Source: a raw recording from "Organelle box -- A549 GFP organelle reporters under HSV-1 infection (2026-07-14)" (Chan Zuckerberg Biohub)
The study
Live A549 human lung adenocarcinoma cells, each well carrying one GFP-tagged organelle marker, are left uninfected or given mCherry-tagged herpes simplex virus 1 (HSV-1) at MOI 3 and imaged on a spinning-disk confocal every 3 h.

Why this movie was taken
It is one of 32 infected fields (wells C6, D6) for this marker, with 17 uninfected fields (A6, B6) for comparison; it was not chosen for what it shows. Top left: GFP-tagged ATP1B3, a plasma membrane marker, as a maximum projection that may not span the cells' whole depth. Top right: label-free phase, one plane. Bottom left: the virus's mCherry, which fills infected cells, one plane. Bottom right: Hoechst (DNA), one plane. Six frames, at 0, 3, 6, 9, 12 and 15 h after virus was added; 0.351 µm per pixel. Cells can move, divide or detach unseen between frames. Fluorescence is shown at fixed contrast with gamma 0.7; the brightest parts can saturate. Bleaching, drift and focus are not corrected.

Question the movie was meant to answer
None is stated for this field; in general, do the plasma membrane marker, cell shape, nuclei and viral mCherry signal change over 15 h after HSV-1 is added, and if so when and in which cells?

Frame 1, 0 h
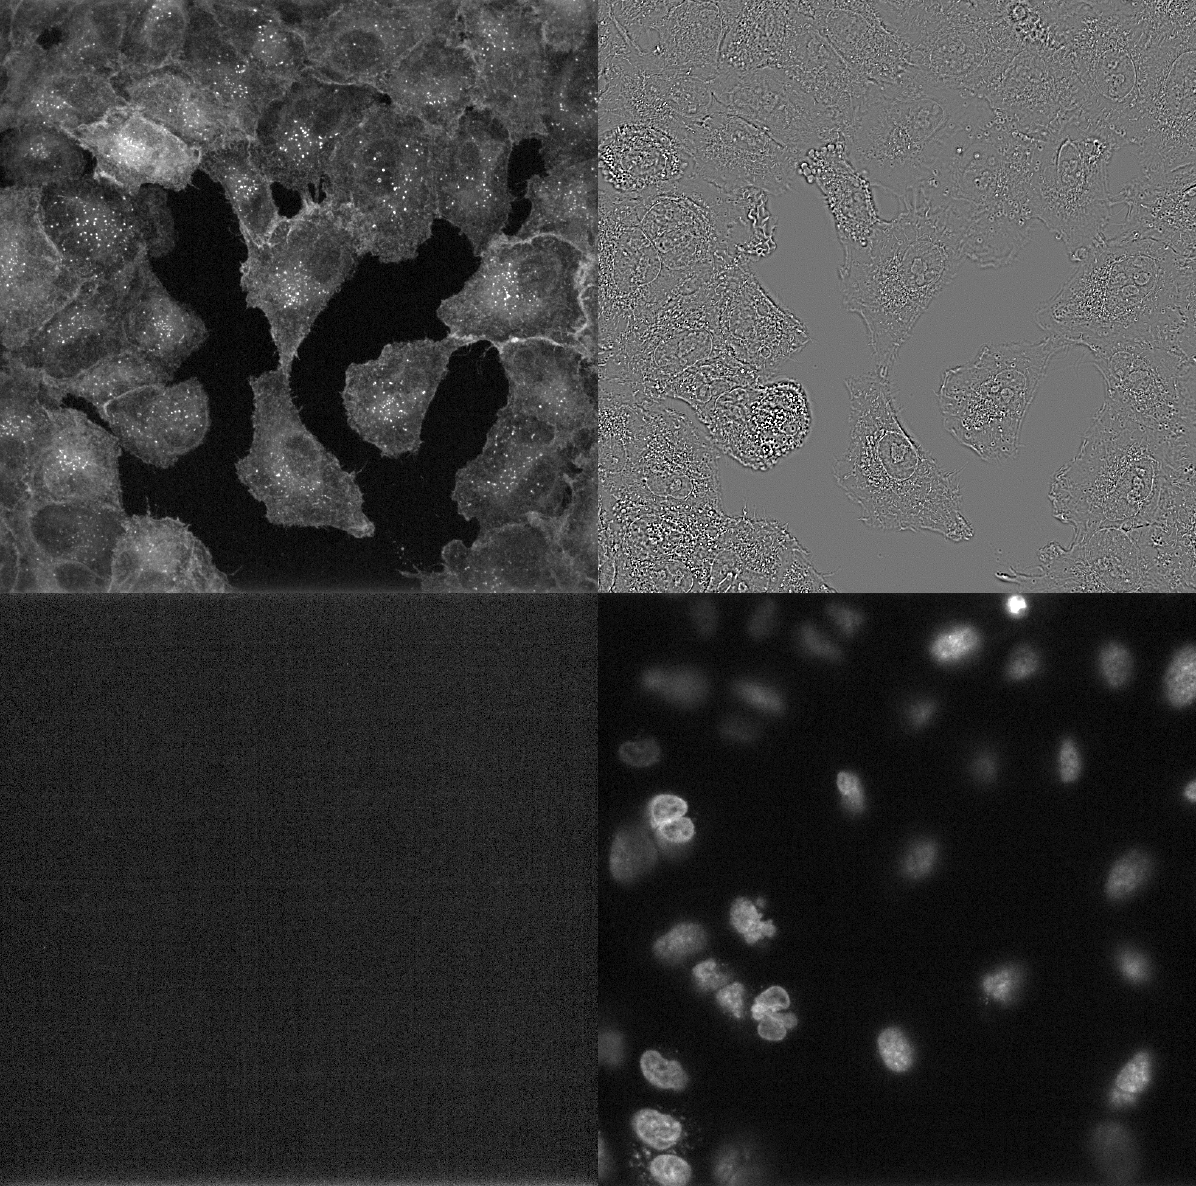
A549 cells are epithelial-like lung tumour cells that spread flat and join at their edges, and here they are about to meet HSV-1. ATP1B3 is a β subunit of the Na⁺/K⁺ pump: it helps the catalytic α subunit fold, leave the ER and reach the surface, where the pump maintains ion gradients. In other work, HSV-1 fuses with the plasma or an endosomal membrane, its capsid travels along microtubules to the nucleus, and viral genes are then expressed in a cascade. At MOI 3, about 95% of cells should receive at least one infectious particle if delivery is random. The mCherry reports viral gene expression, not entry.

The cells are still in their pre-expression state, with no mCherry above background. They form a loose sheet around open gaps, spread and attached, some bridged by thin processes. ATP1B3 marks their surfaces, contacts and fine edge protrusions, and also bright puncta clustered near nuclei, probably endosomes, lysosomes or secretory carriers. Levels differ between cells, with one conspicuously bright. Most nuclei are smooth ovals, but several on one side of the gap are lobed or fragmented, and one is small and intensely condensed, probably mitotic or dying. These abnormalities predate viral expression, so later ones cannot automatically be blamed on HSV-1.

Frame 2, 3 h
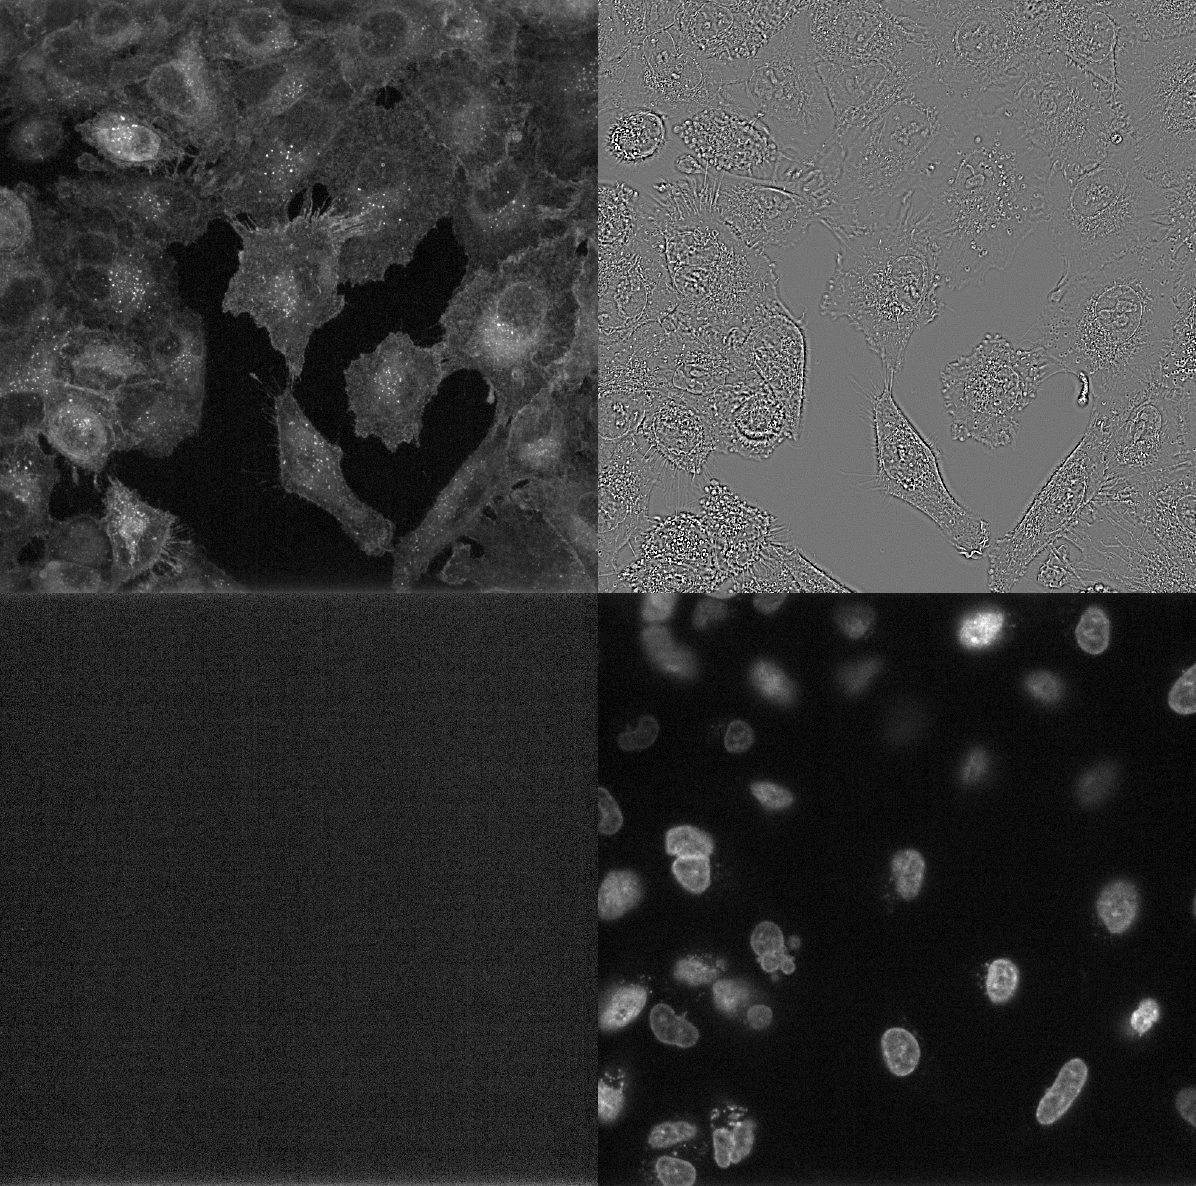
The cells are still in the stage before detectable viral expression: mCherry stays at background, so virus may have entered and begun immediate-early transcription, but the reporter cannot show it yet.

Meanwhile the cells keep migrating and remodelling their contacts. The sheet has advanced into the upper parts of the gap, and one cell at its left margin now has a broad, smooth leading edge. The central cell pulls out a fringe of fine ATP1B3-lined fibres, probably retraction fibres, where it meets the sheet, and the cell below has narrowed into a spindle. The gains and losses cancel: cells still cover about 84% of the field, whereas uninfected fields with gaps gained cover over the same 3 h. One small cell has already rounded up and the ATP1B3-bright cell is blebbing, so rounding starts before any detectable mCherry.

ATP1B3 has dimmed by about a quarter, more than in uninfected fields, but a second infected well hardly dims, so a viral cause is uncertain. Its bright puncta are fewer, as they also are in uninfected wells, so that change need not be viral. Some lobed nuclei persist with smooth, separate lobes, which favours multinucleation or micronuclei over apoptotic fragmentation. The condensed nucleus is no longer visible; its fate is unknown. Hoechst specks beside several nuclei may be dye in lysosomes or extranuclear DNA.

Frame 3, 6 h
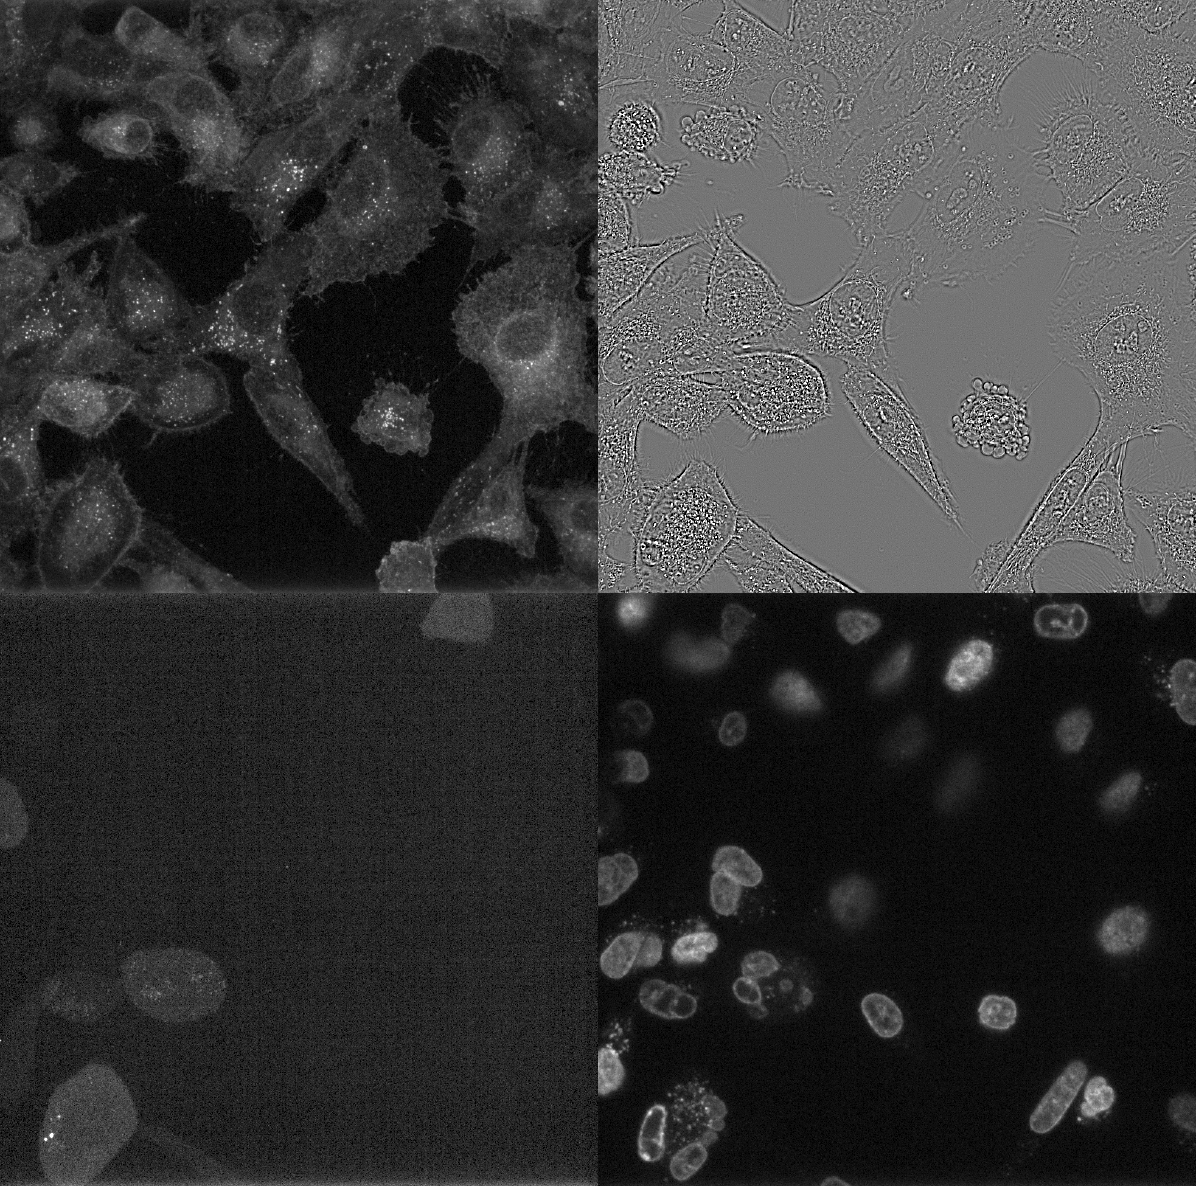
HSV-1 gene expression has crossed the detection threshold in a minority of cells: about four are clearly mCherry-positive, and a few more are faint. Since MOI 3 should reach most cells, this probably reflects uneven timing or efficiency of expression, as seen with other HSV-1 reporters (PMC6570482), so mCherry-negative cells cannot be called uninfected.

Several positive cells now have hollow nuclei, with Hoechst pushed into a rim around dark areas: the topmost cell, the large cell at the lower left and the multilobed cell. In other work, growing viral replication compartments displace host chromatin this way (PMC6832731), so viral DNA replication has probably begun, though no viral DNA is labelled. Small mCherry spots already lie inside hollow nuclei of the lower-left and multilobed cells.

The multilobed cell, probably the one with the broad leading edge at 3 h, has contracted into a smooth oval. mCherry-negative cells also retract: the isolated cell has shrunk and is covered in blebs, and new gaps split the sheet. Cell cover falls from about 84% to 75%, while uninfected sheets close their gaps, so the retraction goes with virus exposure; undetected infection or signals from neighbours could drive it.

ATP1B3 at cell surfaces dims by another quarter, yet puncta brighten in several retracting cells. Uninfected cells keep most of their signal, so bleaching is not the main cause.

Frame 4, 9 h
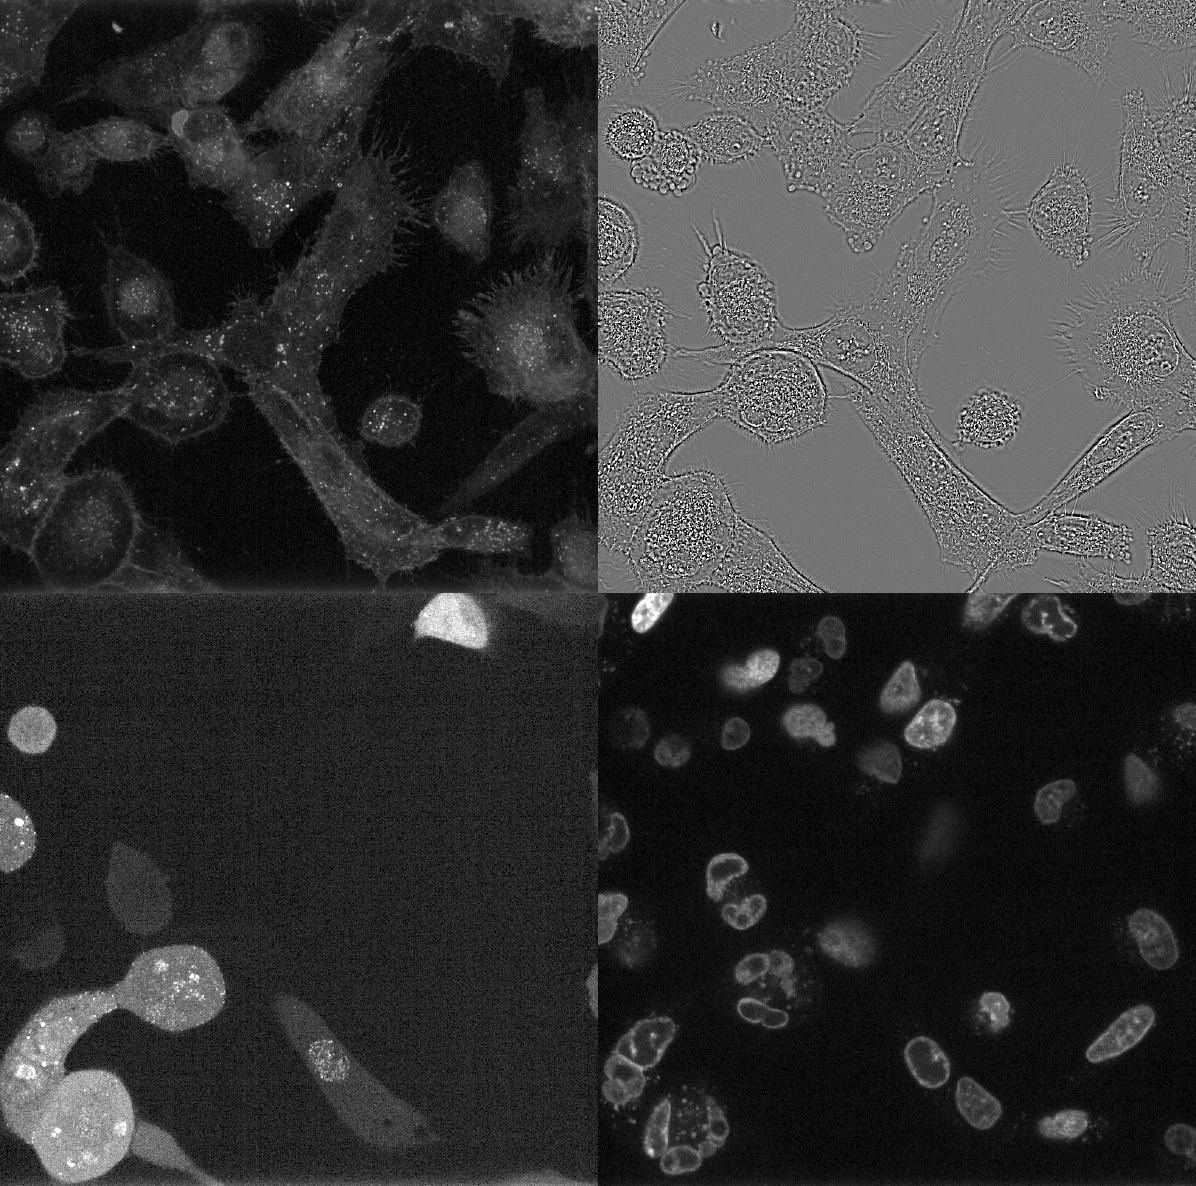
HSV-1 has moved from first detectable expression to strong output: cells that were faint at 6 h are now bright, while the spindle cell and the teardrop-shaped cell above the oval one are newly positive. One mCherry-filled body, the spindle, now encloses two nuclei where one was seen at 6 h; a cell may have joined, fused or divided unseen. Only one of them is Hoechst-rimmed and speckled with mCherry, and in older positive cells bright patches overlie nuclear lobes. The tagged product therefore probably associates with viral replication or capsid-assembly sites, although its identity is not given. Hollow nuclei are spreading too; the teardrop cell already has one while its mCherry is faint.

Retraction has outpaced mCherry. The mostly negative upper sheet has broken into strands, and the large right-hand cell has pulled in, leaving a dense fringe of ATP1B3-lined retraction fibres. Cells now cover about 63% of the field, whereas uninfected fields are confluent by this time, so general culture stress is an unlikely cause; undetected infection or signals from infected neighbours fit better. The small cell that is now bright had been round since 3 h and showed only a trace of mCherry at 6 h. Yet the positive spindle stays stretched, about 80 µm long, so expression does not immediately cause rounding.

ATP1B3 still outlines most cells, but its level within cells is down by about half since 0 h, against roughly a fifth in uninfected cells.

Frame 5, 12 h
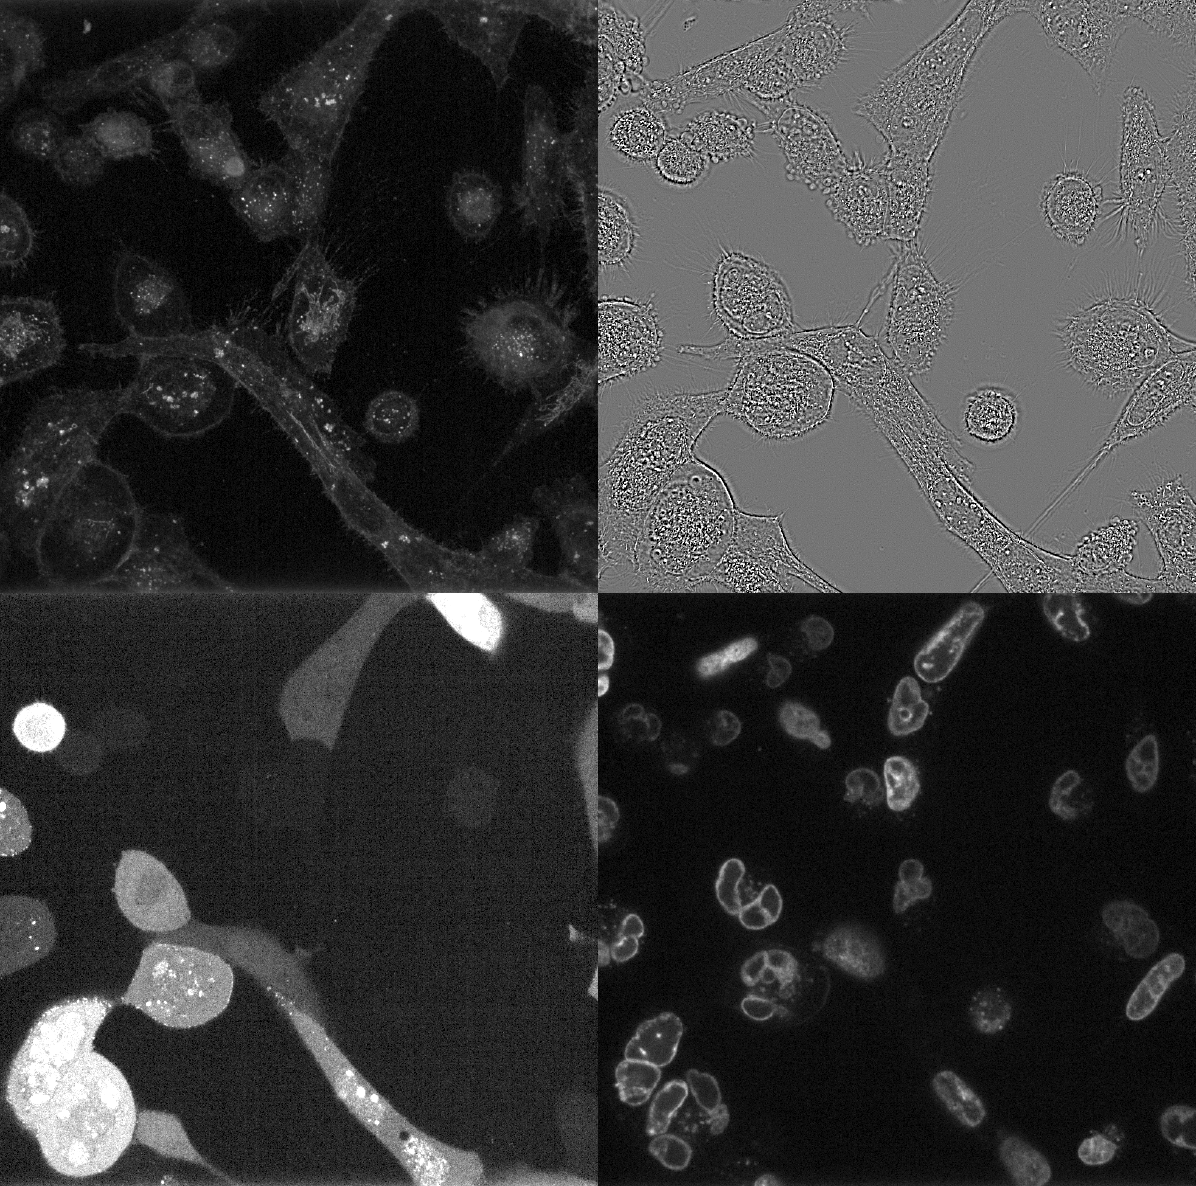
HSV-1 expression is both intensifying in early cells and starting in late ones. mCherry nears saturation in the lower-left pair and the small round cell, while the large upper cell and the cell overlapping the spindle (the central cell of the first hours) turn clearly positive. Fainter mCherry is just detectable in the round right-hand cell, two cells beneath the large upper one and both neighbours of the small round cell. These may be late starters or cells newly infected by progeny virus: in other work, progeny appear from about 6 h and second waves of expression follow at 8 and 11 h (PMC6570482).

The upper cell's nucleus is now chromatin-rimmed, and so are nuclei in two cells still at background mCherry, a narrow cell at the right edge and the cell below the upper strand, so nuclear remodelling can precede visible mCherry. The right-hand spindle's dark nuclear areas look as they did at 3 h and are probably nucleoli.

In the binucleate spindle, one nucleus holds a few large mCherry patches and the other fine speckles. This fits small viral compartments enlarging or merging, as known from other work (PMC6832731). The teardrop cell's mCherry stays diffuse despite hollow nuclei, so chromatin displacement does not require visible patches. Its dark centre coincides with clustered ATP1B3 puncta, probably packed organelles excluding the product. mCherry dots along some cell edges could be virions or vesicles.

The upper sheet keeps fragmenting, and the isolated, nearly mCherry-negative cell is now smooth and round, with dim, granular DNA. ATP1B3 outlines fade further while internal clusters persist, suggesting altered trafficking or lost supply to the surface; uninfected cells hold their signal.

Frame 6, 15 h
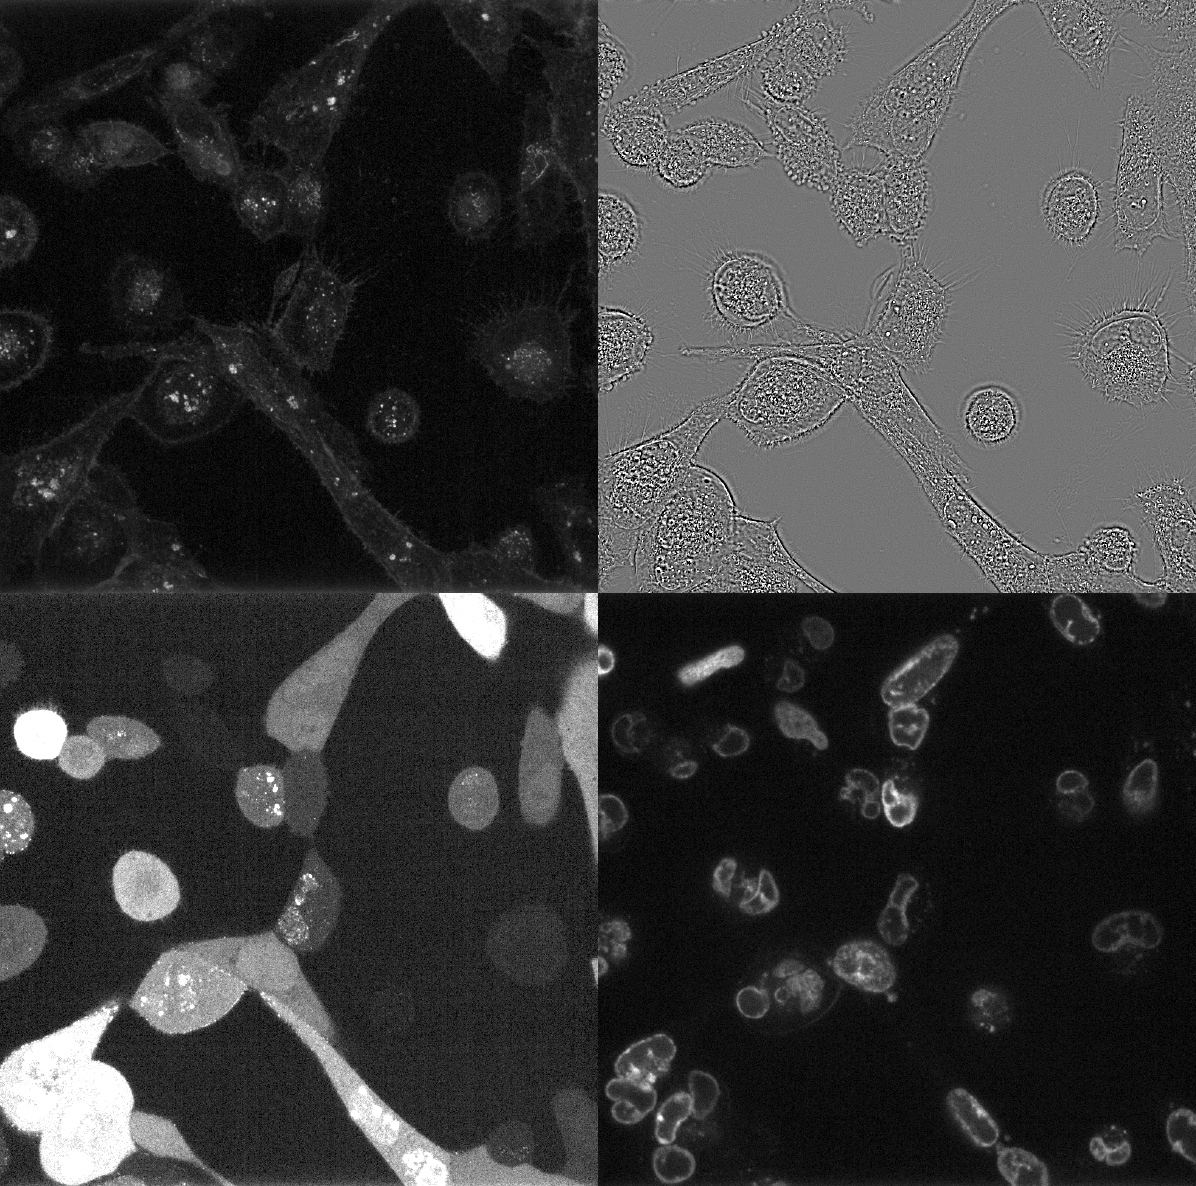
HSV-1 expression has now reached nearly the whole field: mCherry is above background at 35 of 38 nuclei or nuclear lobes. Cells that were only faint at 12 h are bright: the round right-hand cell, the neighbours of the first bright round cell and, less strongly, the two cells beneath the large upper one. Newly positive are the cell hanging below the upper strand, the narrow cell at the right edge and, faintly, the large right-hand cell, whose nucleus is now hollow. They may have been infected at the start and been slow, or infected later by progeny from neighbours; the movie cannot separate these.

The cell below the strand already has bright mCherry patches in its hollow nucleus while its cytoplasm stays dim, whereas the rounded teardrop cell is bright throughout without patches. Nuclear product therefore probably depends on compartment state as well as total expression. In the binucleate spindle, the lagging nucleus now also has large patches. The overlapping cell's nucleus has become granular and rimmed, with diffuse mCherry enrichment.

Two upper-left cells with little mCherry keep filled nuclei, so nuclear change and expression lag together there. The isolated round cell remains barely positive, so its rounding is unexplained. The right-hand spindle has disappeared, by migration or detachment.

Cells now cover about half the field. ATP1B3 within cells is down by about two-thirds since 0 h, against 17–37% in uninfected cells, so bleaching can explain only part. The remaining puncta are fewer and coarse, fitting loss of surface protein through internalisation or reduced supply.

